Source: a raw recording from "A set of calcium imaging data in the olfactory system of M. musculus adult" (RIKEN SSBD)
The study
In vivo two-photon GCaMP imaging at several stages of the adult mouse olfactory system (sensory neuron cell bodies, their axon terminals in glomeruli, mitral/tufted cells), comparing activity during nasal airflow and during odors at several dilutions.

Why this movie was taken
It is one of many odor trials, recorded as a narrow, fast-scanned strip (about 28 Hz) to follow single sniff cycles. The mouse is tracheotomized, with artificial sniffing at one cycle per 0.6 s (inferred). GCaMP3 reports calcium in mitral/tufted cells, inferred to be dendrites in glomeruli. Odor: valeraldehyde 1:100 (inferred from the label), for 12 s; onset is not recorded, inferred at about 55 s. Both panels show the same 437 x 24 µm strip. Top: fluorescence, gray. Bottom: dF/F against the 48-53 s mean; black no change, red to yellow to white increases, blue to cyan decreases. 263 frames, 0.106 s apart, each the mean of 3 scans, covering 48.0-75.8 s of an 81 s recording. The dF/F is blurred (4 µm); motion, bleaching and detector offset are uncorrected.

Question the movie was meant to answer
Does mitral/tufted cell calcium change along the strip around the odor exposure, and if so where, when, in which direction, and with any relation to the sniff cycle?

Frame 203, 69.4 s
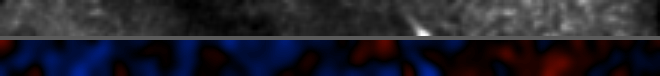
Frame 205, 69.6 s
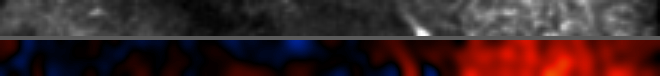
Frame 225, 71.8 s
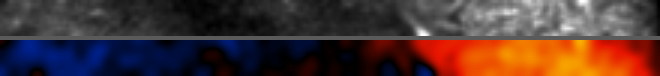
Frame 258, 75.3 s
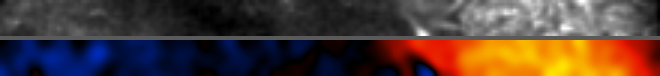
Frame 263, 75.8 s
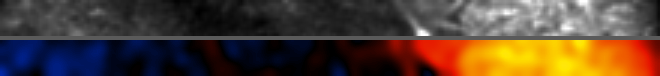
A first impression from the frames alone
After suppression, the territory overshoots for at least 6 s, with a raised floor and enlarged sniff pulses. Seen in frames: mitral/tufted calcium passes its pre-odor mean at 69.1 s, reaches peaks of about 60-72% and troughs of about 28-44%, and is still high when the movie ends. The notes measured the sniff swing at nearly twice its pre-odor size and found the overshoot in three repeat trials. Established knowledge: off-responses occur in mitral cells. Inference: the length and the change in both floor and gain suggest that input or inhibition is reset, and a brief membrane rebound alone is unlikely. The cause is not known.

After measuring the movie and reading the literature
Odor-silenced glomerulus rebounds, with doubled sniff pulses
In all four repeat trials of one odor at one site, a patch of the mouse smell centre that fell silent during the odor began pulsing with each sniff again about 1.4 seconds after the odor's estimated end, and climbed above its starting level with pulses about twice as large until the movie ended; why is untested.

What is missing comes first: there is no blank-air trial, other odor, dilution series, odor monitor or sensory-terminal recording, so the cause of this rebound is untested.

The rebound itself is seen in 4 of 4 trials, all of one territory with one odor at one dilution. During concentrated valeraldehyde the territory fires for about a second, then drops to a flat floor where sniff pulses nearly vanish. The left glomerulus has fallen by 67.5 s, but the first pulse here peaks at 68.4-68.6 s and the pre-odor mean is passed near 69 s. Activity climbs to a maximum near 73 s and is still high, slightly declining, when the movie ends. In display units the late mean is +51 to +56%, and pulses are 2.0 to 2.2 times their earlier size.

Artefact is unlikely. The bright process keeps its brightness, shifts are under two display pixels, the territory regains its pre-odor texture, and neighbours behave differently. Averaging three scans leaves under six frames per sniff, which blunts and jitters pulses, but equally before and after, and cannot raise the mean. The excerpt hides the rebound's end.

The first reader took raised floor and enlarged pulses as two changes. They may share a cause. By the second recovery sniff, with the mean barely above pre-odor, swing is 0.41-0.44 against 0.26-0.28 before. This exceeds a null made from each trial's own pre-odor oscillation in 4 of 4, narrowly in trial 18. Pulses summed with a one-second decay then fit the climb (R2 0.96-0.97). Several measurements go against this simple picture: pulses grow over about three sniffs, not in one step; decay at suppression onset is twice as fast; modelled swing is too small; the pre-odor mean is mispredicted. Whether swing scales with the mean depends on an unknown detector offset.

The likeliest cause (inference, about 60%) is at the nose. PMC11633753, which I opened, reports the same burst, fall below baseline and delayed rebound in the most odor-sensitive glomerulus, finds the collapse in receptor terminals, and models depolarizing block. The chief rival is release from bulb inhibition: PMC13066794 reports inverted, persistent OFF responses in mouse glomeruli and argues sensory inhibition is not the sole cause. The left glomerulus's late undershoot fits that too. Sniff phase did not discriminate. A brief membrane rebound is a poor account, as the reader said.

The source paper was not in the open collection. The rebound is known in kind; what is left as new is its sniff-by-sniff form, in one territory.

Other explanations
1. Lateral or feed-forward bulb inhibition, released at offset with rebound. For: neighbours active while this unit is silent; left unit undershoots as this one overshoots; inverted OFF responses in mouse bulb, argued not to come from sensory-neuron inhibition alone (PMC13066794). Against: the prompt onset burst and near-total loss of sniff modulation fit lost input at least as well; recovery begins about 1 s after the neighbour falls. 28%.
2. Receptor-neuron inhibition by the odor (no block) with post-inhibitory rebound. For: suppression below baseline. Against: strong initial excitation. 5%.
3. Airflow-driven gain raised after the odor. For: T phase relative to the left unit is nearly the same pre (0.13-0.14 cycle) and post (0.11-0.12) (trials 16, 18, 19). Against: the left unit's swing falls; odor itself shifts phase little, so phase does not discriminate. 4%, and it could combine with the main explanation.
4. Brief intrinsic mitral-cell rebound. Against: builds over about 4 s, lasts at least 6 s, follows each sniff. 2%.
5. Focus, motion, bleaching, display or averaging artefact. Against: stable process, small shifts, restored texture, neighbours changing differently, four repeats. 1%.
6. Indicator nonlinearity or multiplicative brightness as sole cause of the larger swing. For: swing/mean nearly constant in the gray panel. Against: it rises about 35-43% in the display panel; swing already about 1.5-fold at nearly matched brightness. May contribute; does not explain the raised level.

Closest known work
Nearest: PMC11633753 (opened at passages). Same: mitral/tufted glomerulus most sensitive to an odor, strong concentration, transient, fall below baseline, delayed rebound whose delay grows with strength; adaptation also in receptor terminals; attributed to depolarizing block. Differs: ethyl tiglate, GCaMP6f, no artificial sniffing; the passages read do not report sniff-pulse size during the rebound. Left as new: only the sniff-by-sniff form of the rebound (pulses enlarged before the floor rises), in one territory.
PMC13066794 (opened at passages). Same: mitral/tufted dendrites, inverted persistent OFF responses, rebound excitation after suppression mentioned. Differs: population level, mesoscale imaging, no artificial sniffing in the passages read, 5 s odors; argues against sensory inhibition as the sole cause.
PMC11908152 (not opened; abstract only): non-monotonic mitral/tufted glomerular concentration responses.
PMC3578271 (not opened; abstract only): juxtaglomerular neurons code odor offset.

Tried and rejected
Focus, motion, duplicate frames (rejected). Purely multiplicative brightness scaling (swing/mean depends on detector offset, so steady state is inconclusive; rejected at the second sniff against a trend-plus-pre-odor-oscillation null, 4 of 4, narrow in trial 18). A one-sniff gain step (not supported; swing grows over about three sniffs). Sniff phase as a test of odor-driven vs airflow-driven rebound (not discriminating). Linear summation (fits recovery; decay constant and pre-odor mean do not transfer). One script failed on a coding error. Remaining 5 s of recording, blank air and other odors not available.

